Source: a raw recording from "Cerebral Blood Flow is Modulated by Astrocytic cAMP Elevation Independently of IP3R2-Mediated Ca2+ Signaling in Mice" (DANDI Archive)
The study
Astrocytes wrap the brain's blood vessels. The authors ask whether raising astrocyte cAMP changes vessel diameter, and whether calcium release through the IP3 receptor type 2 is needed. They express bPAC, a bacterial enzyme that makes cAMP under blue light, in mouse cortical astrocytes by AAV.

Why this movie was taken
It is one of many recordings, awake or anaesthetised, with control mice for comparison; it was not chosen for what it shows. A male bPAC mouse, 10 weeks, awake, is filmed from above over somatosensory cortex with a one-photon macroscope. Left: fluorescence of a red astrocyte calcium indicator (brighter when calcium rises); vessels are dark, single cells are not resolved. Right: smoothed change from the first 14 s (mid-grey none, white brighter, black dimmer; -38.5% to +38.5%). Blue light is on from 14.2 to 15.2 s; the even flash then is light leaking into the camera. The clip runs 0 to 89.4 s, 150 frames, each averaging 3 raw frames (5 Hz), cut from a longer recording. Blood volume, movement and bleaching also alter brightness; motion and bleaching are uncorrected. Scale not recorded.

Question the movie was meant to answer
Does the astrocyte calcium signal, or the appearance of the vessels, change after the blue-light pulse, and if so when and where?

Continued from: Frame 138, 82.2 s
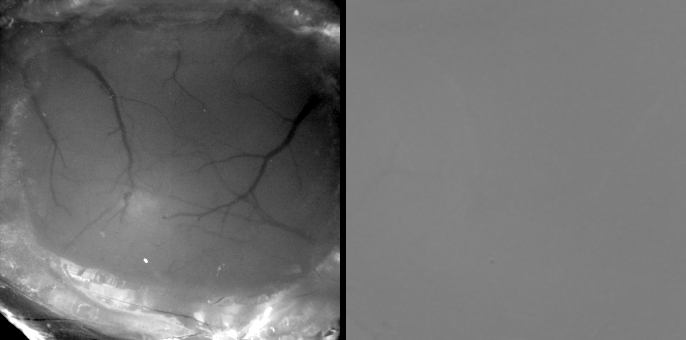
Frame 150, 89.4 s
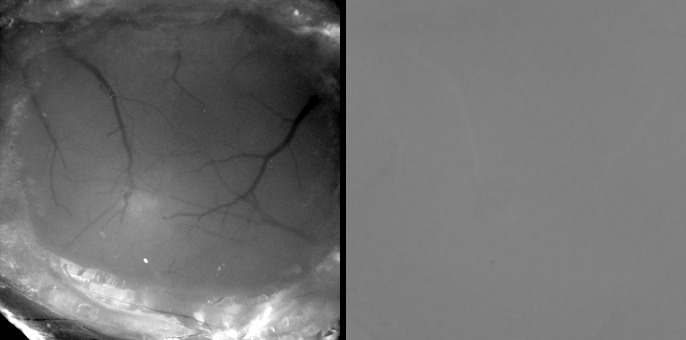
The main surface vessels probably stay slightly constricted or hold a little less blood than before the pulse, while the astrocytes remain near resting calcium. The long vessel and the branching tree stay faintly brighter than the tissue throughout, strongest at 86.4 to 87.0 s and about half as strong at 88.2 s. The raw outlines show at most a percent or two of narrowing, so a small focus change or slow drift could also contribute. The fine arching vessel stays faintly dark.

Cortex brightens by about 3% at 87.0 s, with the V-shaped weak responder visible, but is back near zero by 88.2 s, too brief and small to call a calcium release.

The recording thus ends with one large astrocyte response, within about two seconds of the light, probably calcium triggered through bPAC. No sustained dilation of the main vessels followed, and the late vessel changes resemble spontaneous fluctuations. An awake control mouse showed no such response to the same pulse, and this mouse responded strongly even under anaesthesia to a longer pulse, so neither arousal nor a direct light effect on the indicator is a likely sole cause. More controls are needed to confirm this, and only blocking IP3R2 can test the route.

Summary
Astrocytes sit between neurons and blood vessels, so a second messenger raised inside them could alter both calcium release and vessel tone. Before the pulse the cortex was near resting signal, apart from a spontaneous 5% brightening near 10 s with a brief swing in vessel brightness. The blue pulse (14.2 to 15.2 s) should have driven bPAC to make cAMP, which the movie does not report. The astrocyte signal was already rising during the pulse, stood at 35 to 40% above baseline from 15.6 to 16.8 s between the long vessel and the nearby window edge, and was weaker around the branching tree. It fell quickly and almost synchronously until about 20 s, held a plateau near 15% to about 27 s, then left a tail of several percent that reached zero only after about 71 s. Pumps clearing calcium probably explain most of the fast fall, with blood absorption or indicator recovery possibly contributing. Small brightness episodes followed near 44 s and 67 s. The main surface vessels showed no sustained dilation; from about 53 s they looked very slightly less blood-filled. One fine arching vessel stayed faintly darker from about 31 s.

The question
For calcium, largely yes. The astrocyte signal is high at 15.6 s, peaks by about 16.2 s, is falling by 17.4 s and is modest by 28.2 s. It covers the cortex, is strongest beside the indicator-bright patch and well exceeds the non-neural rim. The last step up to 16.2 s is shared by the rim, so it is weak evidence; what argues against leaked light is that the signal stays high after the light ends. Three other recordings of awake bPAC mice, one from this mouse, responded similarly, while an awake control was back at its pre-pulse level by 15.6 s although it later showed large spontaneous signals. This mouse also responded strongly under ketamine-xylazine, to a 3 s pulse. Direct light effects and arousal are therefore unlikely sole causes, though one control is few, and IP3R2 is not tested here.

The vessel answer is weak. Faint bright traces at 22 to 28 s, with the long vessel about 2 to 3% narrower than near 20 s, and from about 53 s onward (clearest at 67 s) suggest slight constriction or less blood. The early trace was not found in the other bPAC recordings, and similar faint changes preceded the pulse, so none can be assigned to cAMP. The arching vessel's dark trace was not seen in this mouse's other awake recording.

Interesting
1. The V-shaped area beside the patch responds about 10 to 15% less than its surroundings in every rise, including the spontaneous one before the pulse, and is in the same place in this mouse's other recordings. It is not darker at rest. Weaker indicator response or extra light that does not report calcium fits better than overlying blood or movement, and weak bPAC alone would not affect spontaneous rises. I am confident it is fixed, less of the cause. Two-photon imaging with a vessel dye and later histology for bPAC and indicator would separate these.

2. The signal decays in phases: fast until about 20 s, then a plateau and slow tail. Lingering cAMP might sustain low calcium release or entry; in neurons the bPAC cAMP signal halves over about 10 s (PMC8522238). Yet cortical beta-receptor blockade, which removed the cAMP response to noradrenaline, left astrocyte calcium unchanged (PMC6981284), so cAMP need not drive calcium in every setting. Slow indicator recovery or drift is possible; confidence is low. A cAMP sensor and IP3R2-deficient mice would help.

3. Near 67 s, the vessel trees and the cortex brightened together, and the cortex lagged the vessels by about a second in recovering. Similar late episodes appear in this mouse's other awake recording but not under anaesthesia, which fits arousal or movement; locomotion is known to bring an early blood decrease in large cerebral veins (PMC11931294). I am moderately confident in the timing, less in the cause. Pupil and movement tracking, haemoglobin-corrected imaging and adrenergic blockers would test it.

